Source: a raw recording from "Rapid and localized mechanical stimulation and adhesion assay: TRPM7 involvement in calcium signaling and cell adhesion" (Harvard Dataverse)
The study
The authors vibrate a soft gel beside single human umbilical vein endothelial cells (HUVECs) with a glass probe and record intracellular calcium. One series varies the gel coating; the other compares siRNA against the ion channel TRPM7 with non-targeting siRNA.

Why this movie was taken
It is one of many recordings in the siRNA series, from the non-targeting control group (siRNA 2 days earlier), on fibronectin-coated 20 kPa polyacrylamide at 37 C. Left: DIC. Right: same field, YPet/ECFP ratio of the Cameleon calcium sensor (higher = more calcium); log colours: blue <=1.5, cyan 2.0, green 2.7, yellow 3.7, red >=5. Brightness follows sensor fluorescence; colour in dim areas is unreliable. 40x widefield, about 0.4 µm per pixel (inferred). There are 32 unevenly spaced frames over 0-707 s: every 30 s to 120 s, a gap to 198 s, every 6-11 s to 287 s, then every 30 s. The stimulus falls in the gap (frames 5-6): probe set about 6 µm from the cell edge, vibrated briefly at about 207 Hz, then lifted. The vibration is not filmed and the probe position is not logged. Fluorescence was smoothed and background-subtracted per frame, with no bleach or drift correction.

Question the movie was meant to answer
Does the calcium ratio in this control cell differ before and after the stimulus, and if so where, when and for how long?

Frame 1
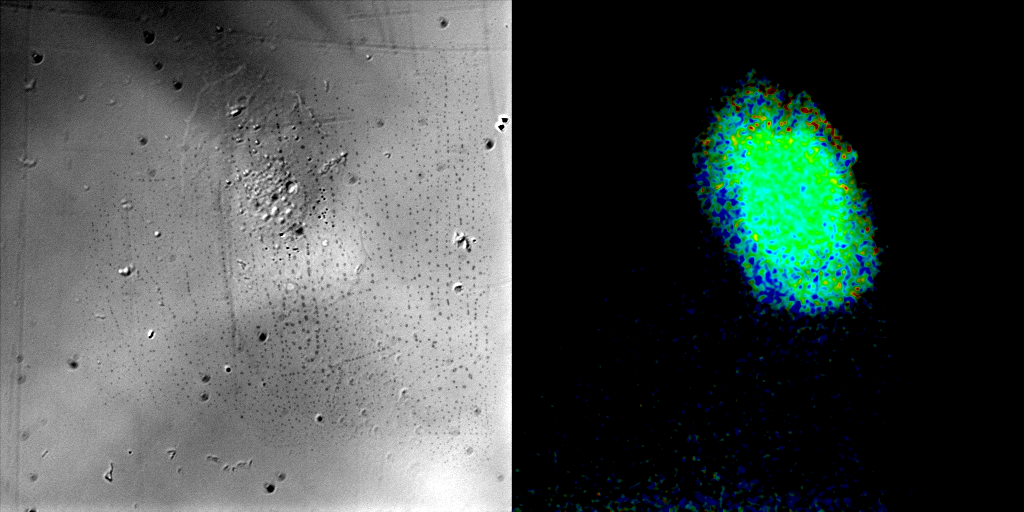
A single endothelial cell sits spread on fibronectin-coated gel, gripping it through integrins linked to actin, so it can sense strain in the gel. Endothelial cells normally hold cytosolic calcium near 100 nM: pumps export it or load it into the endoplasmic reticulum, against leaks from outside and from the stores. Opening channels in either membrane can raise it within seconds. The Cameleon sensor reports this because calcium-bound calmodulin folds onto its target peptide, raising energy transfer from ECFP to YPet. The experiment asks whether shaking the gel beside the cell, without touching it, opens such a pathway. TRPM7, a calcium-permeable channel, is the candidate; this non-targeting control should still have it.

Before the stimulus the cell looks at rest. Its interior holds a median ratio of about 2.3, mostly between 2 and 2.7, with no hot spot; one frame cannot exclude slow oscillation. One long flank reads about 2.1 and the other about 2.4, even where the sensor is bright. That could be a slight offset between the YPet and ECFP images as easily as a calcium gradient. The sensor outlines an oval cell, with granules and vesicles crowded in its thicker centre, probably around the nucleus; in DIC its thin margin almost merges with the gel. High and low values speckling that margin lie where the sensor is dim, so they are not evidence of calcium entry at the edge.

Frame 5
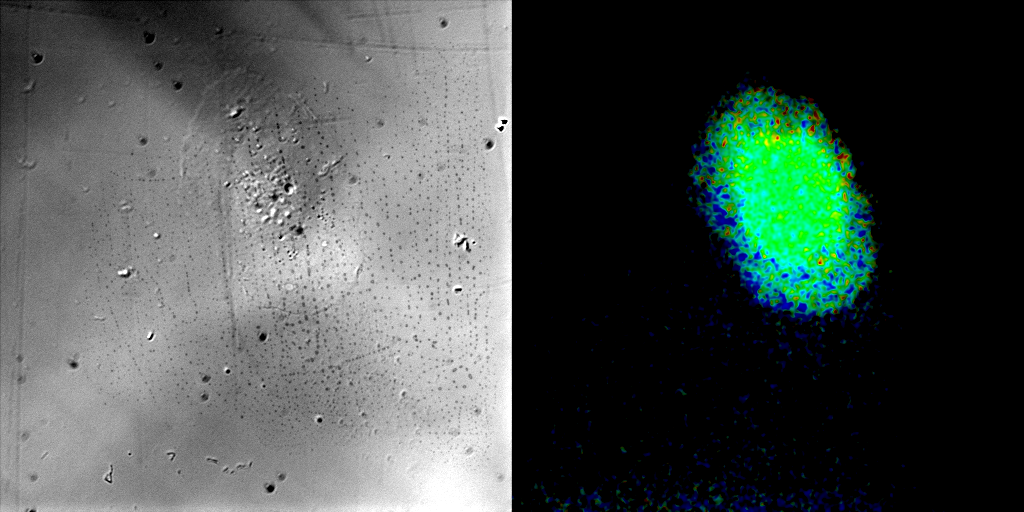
The cell holds its calcium near rest through this baseline: leak into the cytosol and removal by pumps appear roughly balanced. The median interior ratio creeps only from about 2.3 to 2.4 over the five frames, with no wave or local burst. By the recording schedule this last frame is at about 120 s, not 91 s, and is the final one before the vibration. At 30 s sampling, a brief spike could still have been missed.

In this last frame the interior reads about 4% above the first four almost throughout. That could be a small spontaneous rise; the gel texture stays equally sharp, so a focus change is an unlikely cause. It sets how large a later change must be to count. The flank that read lower at the start still does.

The resting cell is also working its edge. Thin ridges appear and shift along the margin at one pole: short segments at 60 s, a thicker one at 90 s, then a longer, fainter line at 120 s, with other ridges at the opposite pole. These are probably ruffles, in which actin polymerisation lifts the membrane; resting cells in other systems form such transient protrusions spontaneously (PMC3914813). The outline and vesicle cluster hold to within about 1 µm, so adhesion looks stable.

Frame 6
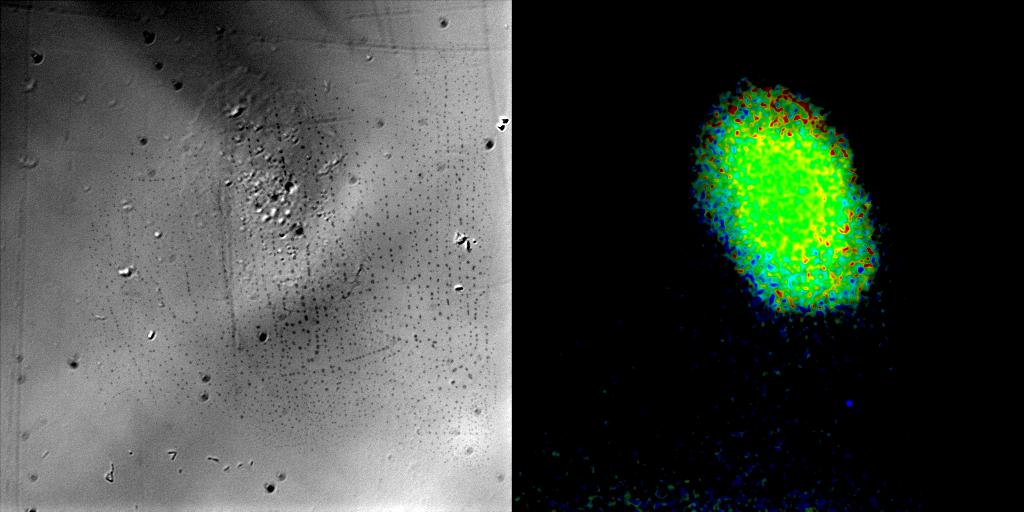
The cell now holds more calcium than in any baseline frame. By the recording schedule this frame is at about 198 s, the first after the vibration. The median interior ratio has moved from about 2.3 to 2.8, a rise of more than 20%, well beyond the roughly 4% step in the last baseline frame and with no loss of focus. One frame still cannot show whether it will last.

The rise spans the whole cell, 22 to 26% in every interior region and only slightly weaker over the thick centre, with no front or hot spot; red patches at one pole lie in dim margin. Calcium entering locally could have spread within seconds, so the unfilmed gap hides onset, origin and any higher peak. Vibrating gel in the same way beside other HUVECs raised calcium across most cells; removing external calcium abolished most responses, while emptying the stores left mainly local ones (PMC3203865). So strain-opened channels, amplified by store release, are the probable cause here, but the frame cannot show either step or whether TRPM7 took part.

Loose particles on the gel beyond one pole have gone and the DIC shading has changed, probably because the probe was set down and lifted in the gap. Vesicles and margin stay in place, so the cell did not detach or visibly retract.

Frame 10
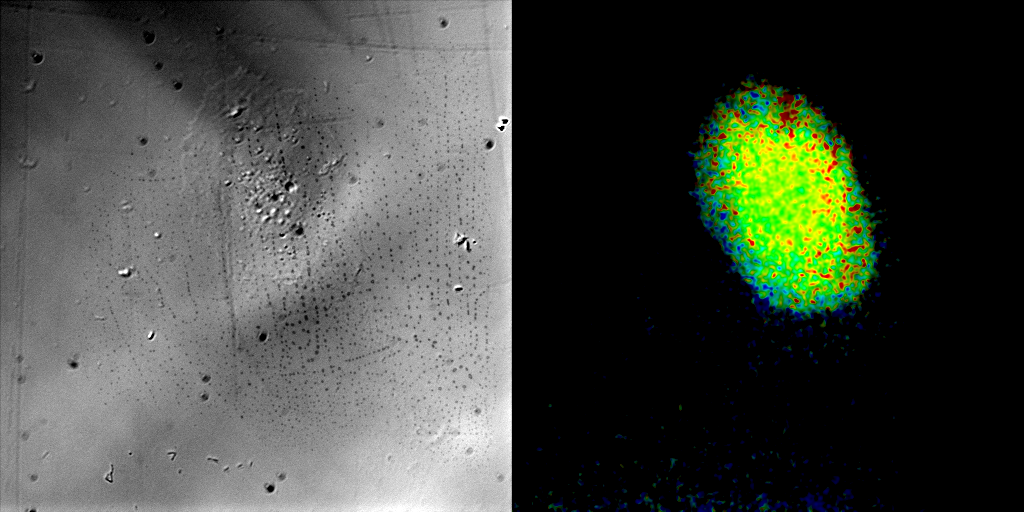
The cell's calcium keeps climbing instead of returning to baseline: influx or store release still outpaces the pumps. By the recording schedule this interval runs only from about 204 to 224 s, just after filming resumed. The median interior ratio rises at every frame, from about 2.9 to 3.2, somewhat faster in the second half, and nearly everywhere at once. No wave crosses the cell, and the flank that reads higher is the same one as before the stimulus and rises by a similar proportion, so it does not mark an entry site.

A climb this steady means we are not watching recovery from a large hidden peak, unless an earlier brief one had already passed. It also fits poorly with a probe-opened channel that shuts as soon as the vibration stops; continuing store release or slow entry is more likely, but nothing here separates them. Faster bleaching of ECFP than YPet could push the ratio up with frequent exposures. However, more than half of the rise so far had already occurred by the first frame after the unfilmed gap, and the five baseline exposures shifted the ratio by only about 5%. Vesicles and margin hold position, so adhesion looks intact.

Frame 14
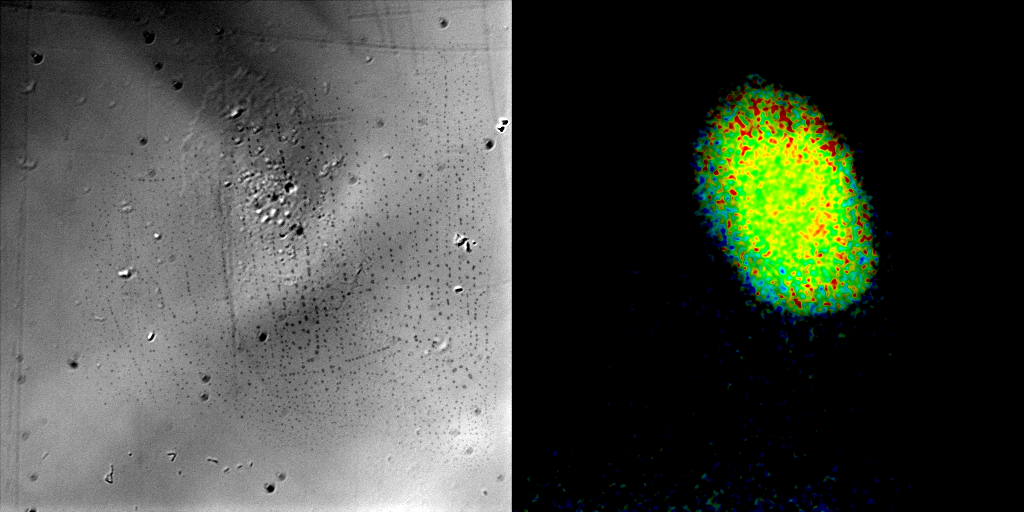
The cell's calcium reaches its crest: influx or store release and removal by the pumps come briefly into balance at a raised level. By the recording schedule this stretch runs from about 230 to 253 s. The median interior ratio stays at about 3.2 to 3.3, highest near 246 s and some 40% above baseline, and differences between these frames are about 1%. Centre, poles and both flanks crest together to within a frame or two, so the balance is cell-wide. In the group's earlier HUVEC work a change above 10% counted as a response, and one that reached at least half-size at the far side counted as global (PMC3203865); this cell meets both descriptions.

Exposures are still frequent, so steady bleaching drift should have kept pushing the ratio upward; the crest weakens that explanation. High-ratio patches become more extensive at one pole, but in dim margin where noise can produce them, so they do not show local entry.

The vesicle cluster and outline hold position. The margin shows only faint lines, without a distinct new ruffle or retraction.

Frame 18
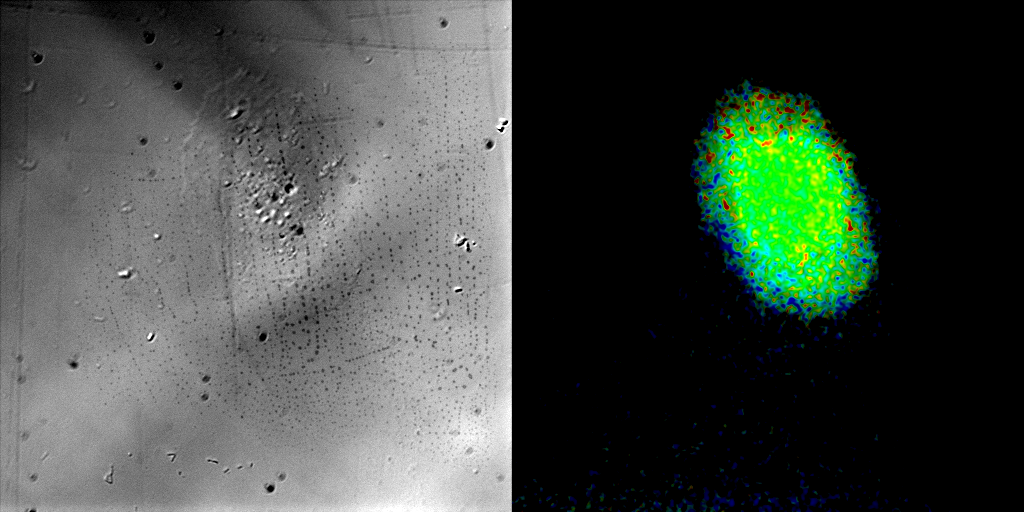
The cell is now bringing its calcium down: removal outpaces entry and store leak. By the recording schedule this interval runs from about 261 to 287 s. The median interior ratio falls at every frame, from about 3.1 to 2.7, so the cell has given back more than half of its rise about 40 s after the crest. Centre, poles and flanks pass the halfway point within about 8 s of one another, roughly the frame spacing. The fall has no visible receding front, as expected if pumps work throughout the cell. Probably the influx or release has waned while pumps in the endoplasmic reticulum and plasma membrane keep clearing calcium; the frames cannot say which pathway closed.

Exposures stayed frequent, so steady bleaching drift cannot explain the reversal, and a slow calcium transient is the better reading. The gel texture stays sharp and the bright centre falls with the rest, so focus or dim-margin noise is not the source. Vesicles and outline hold position and the margin stays quiet, so adhesion still looks intact.

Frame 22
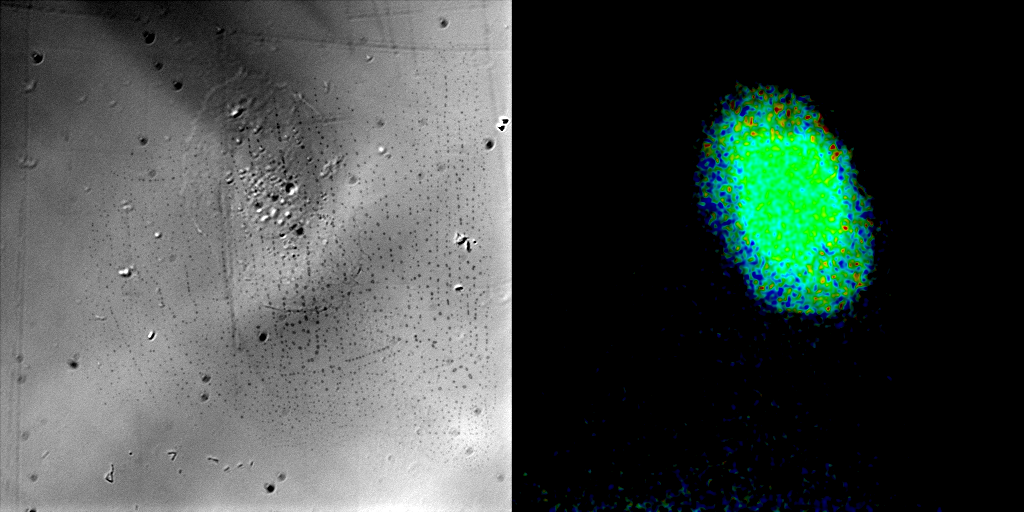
The cell finishes clearing its extra calcium and settles back into its resting range. By the recording schedule this interval runs from about 317 to 407 s. The median interior ratio eases from about 2.5 to 2.4, in ever smaller steps: about a quarter of the rise remains at 317 s and only about 5% at 407 s. This slowing, with a time constant near 1 min since the crest, fits pumps that export less as calcium falls, until removal again balances leak. The decline remains cell-wide, without a retreating front.

Irreversible bleaching would not bring the ratio back to baseline, so a calcium transient lasting roughly 2 to 3 min after the stimulus gap is now well supported. One cell cannot prove the vibration caused it or reveal whether TRPM7 or stores supplied the calcium.

As calcium nears rest the margin becomes active. At one pole a short ridge shows at 347 s, sharpens at 377 s and spreads along the edge by 407 s, at nearly the same place that rippled before the stimulus. Gel texture and cell outline barely change, so this is probably a growing actin-driven ruffle and not refocusing or retraction.

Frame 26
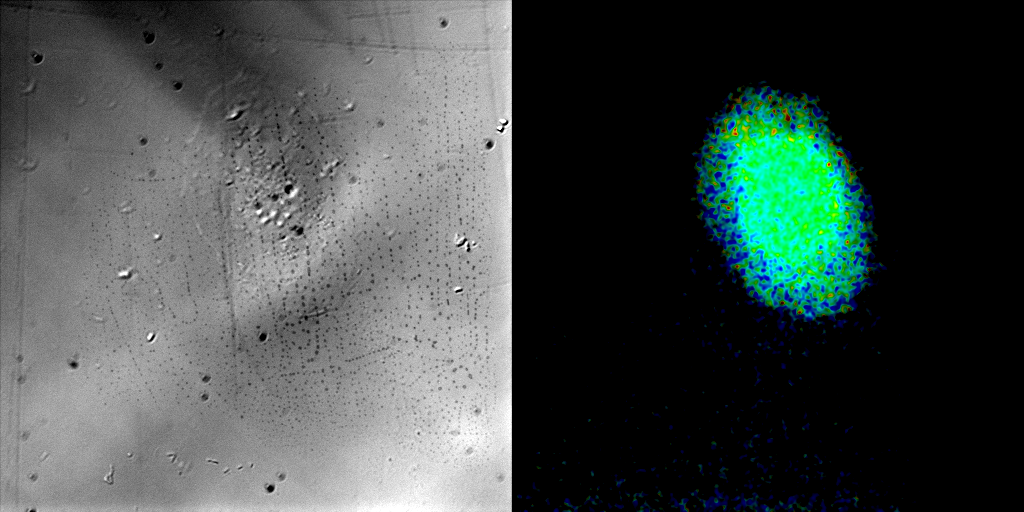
The cell holds its calcium at rest, with leak and removal back in approximate balance. By the recording schedule this interval runs from about 437 to 527 s, and the median interior ratio eases only from about 2.32 to 2.26, at or a little below its starting level. No second rise, wave or local burst appears, so the cell shows a single transient rather than oscillations, though sampling every 30 s could miss short spikes. Any residual drift is downward, which also argues against cumulative bleaching as the source of the earlier rise.

The margin does not simply quieten; its ruffle moves. At 437 s a long thin ridge follows the shoulder between the pole and one flank; by 467 s it is patchier and reaches farther up that flank. Little remains at 497 s, and at 527 s a short, thick ridge stands at the tip of the pole. The gel stays sharp while the ridge changes place, so actin-driven protrusion that travels along the edge or starts afresh explains it better than focus. The central vesicles become slightly less crisp without the cluster leaving its place, which fits a small change in cell height or vesicle position. The sensor outline stays put, so there is no sign of retraction.

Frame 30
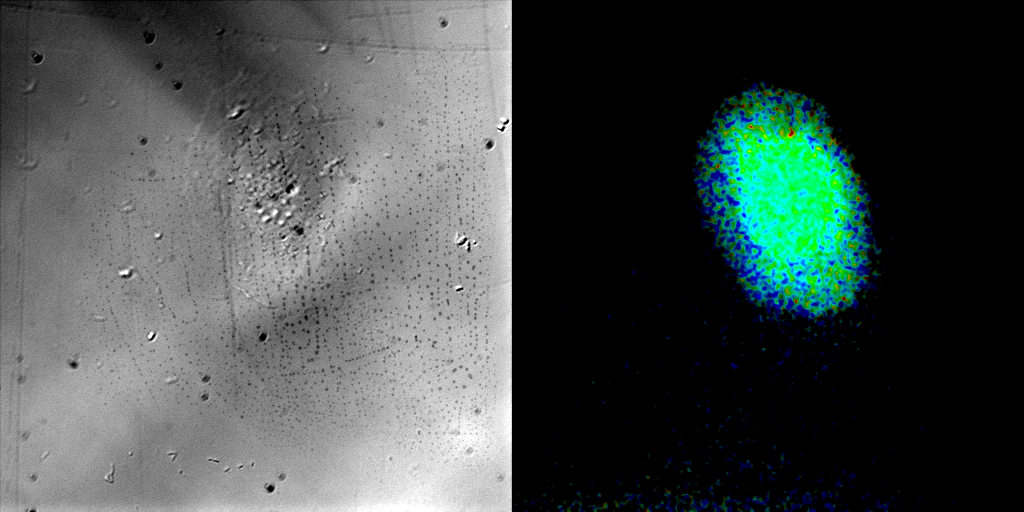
The cell keeps its calcium at rest for another two minutes (about 557 to 647 s by the recording schedule). The median interior ratio stays near 2.2, with no second rise, wave or lasting hot spot. Leak and pumping therefore still balance, and nothing suggests a delayed second phase of influx. It now sits about 3% below its starting level; slow sensor bleaching or slightly lower resting calcium could each account for so little. The low values along one flank belong to the offset present from the start and are not evidence of a local fall.

The membrane is less quiet. At one pole a thick ridge and a separate arc on the neighbouring shoulder stand out at 557 s; the ridge then thins over the next two frames without fully vanishing. By 647 s a longer edge has formed along the shoulder instead. Gel texture stays equally sharp throughout, so this is probably repeated, actin-driven ruffling at shifting sites along the margin. No cell-wide calcium change accompanies it. The sensor outline and vesicle cluster stay put, so there is no sign of retraction or lost adhesion.

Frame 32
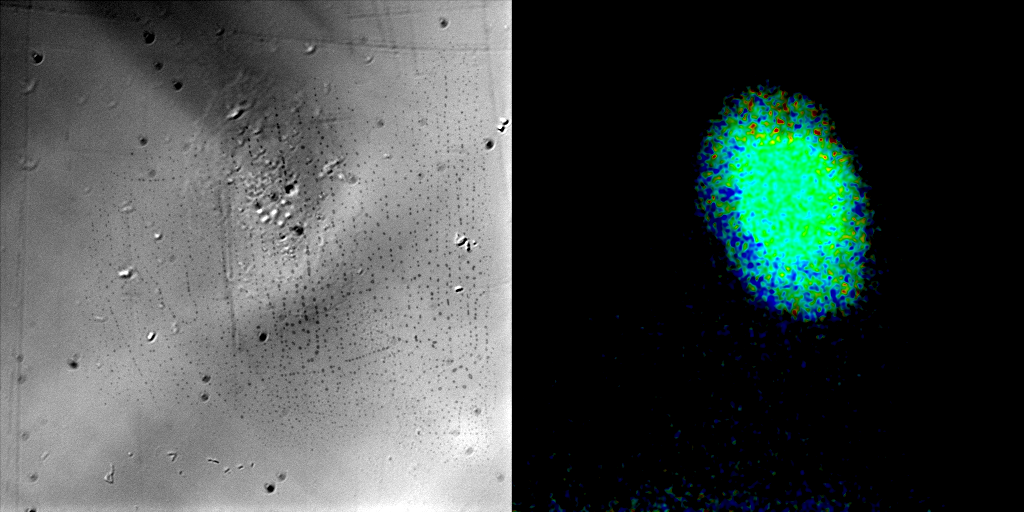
The cell ends the recording at calcium rest, with leak and pumping still balanced. By the recording schedule this is about 677 to 707 s, and the median interior ratio stays near 2.2 with no late rise. High-ratio specks at one pole lie in dim margin and do not show entry.

The edge along the shoulder of one pole thickens at 677 s and has faded by 707 s while the gel texture stays sharp, which fits another ruffle ending. Outline and vesicle cluster hold, so adhesion survived.

Overall, the cell shows one modest, cell-wide transient: already about half-risen at 198 s, highest around 236 to 253 s at some 40% above baseline, half-recovered near 280 s and near baseline by about 375 to 410 s, without recurrence. Its timing fits a response to vibration, probably through channel opening and store release, but the unfilmed gap hides its origin. A spontaneous transient remains possible, and TRPM7's role requires comparison with the knockdown cells. The ruffling was present before the stimulus, so the vibration did not start it.

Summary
This endothelial cell grips its gel through integrins and actin, so gel strain can reach channels that admit calcium or release it from stores. Pumps then clear the calcium, and Cameleon reports the balance. Times below follow the recording schedule; the frames labelled 114, 388 and 570 s are about 198, 287 and 527 s.

From 0 to 120 s the cell stays near rest, at a median interior ratio of 2.3 to 2.4. By 198 s, after the unfilmed vibration, it reads about 2.8. It climbs to about 3.3 (some 40% above baseline) by 236 to 253 s, falls to 2.7 by 287 s, and is back in its resting range by about 375 to 410 s. The rise and fall are cell-wide, without a wave. Calcium then stays at rest to 707 s. The margin ruffles both before the stimulus and after recovery, while the outline and vesicle cluster hold, so adhesion survives.

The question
Yes, with an unfilmed onset. The ratio differs before and after the stimulus: the frame at 0 s shows rest, those labelled 114 and 388 s show the raised ratio, and those labelled 570 and 707 s show recovery. The change spans the cell interior, which rises by 40 to 46% in every region; dim margins cannot be interpreted. The raised state is filmed from 198 s to roughly 350 s, so it lasts at least about 2.5 min, plus an unknown part of the 78 s gap. The return to baseline argues against irreversible bleaching, and the gel stays in focus. Onset, origin and any earlier peak are hidden. Vibration is the likely cause: in other HUVECs it raised calcium through external entry and store release (PMC3203865). Two further control cells from this series also stay flat before the stimulus and rise by about 10 and 18% after it. These cells cannot exclude probe handling. Two TRPM7-knockdown recordings gave one large, brief rise and one change below 5%, too few to judge TRPM7.

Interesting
First, calcium keeps rising after filming resumes, cresting about 50 s later. The two other control cells also crest after filming resumes, about 17 and 55 s later. This suggests continuing store release or store-operated entry rather than only brief channel opening. Confidence is moderate for the timing and low for the mechanism. Film continuously through the vibration, with external calcium removed or stores emptied, and include sham probe placement.

Second, while calcium is raised, the thick centre, probably the nuclear region, reads 2 to 3% below the surrounding cytoplasm, a difference of 1% or less at baseline and after recovery. It crests and falls together with the cytoplasm, so it does not lag. A slightly smaller nuclear rise, cell thickness or out-of-focus light could explain it. Confidence is low. Use confocal imaging with nuclear and cytosolic sensors.

Third, thin ridges form and shift along the margin at 60 to 120 s, are faint from about 200 to 290 s while calcium is high, and return from about 347 s. Ruffling may pause during the transient, although in other cells store-operated entry supports ruffling (PMC5428229), and changed DIC shading or chance could explain the lull. Confidence is moderate for ruffling before and after, low for the link with calcium. Image labelled actin and calcium together in stimulated and sham cells.

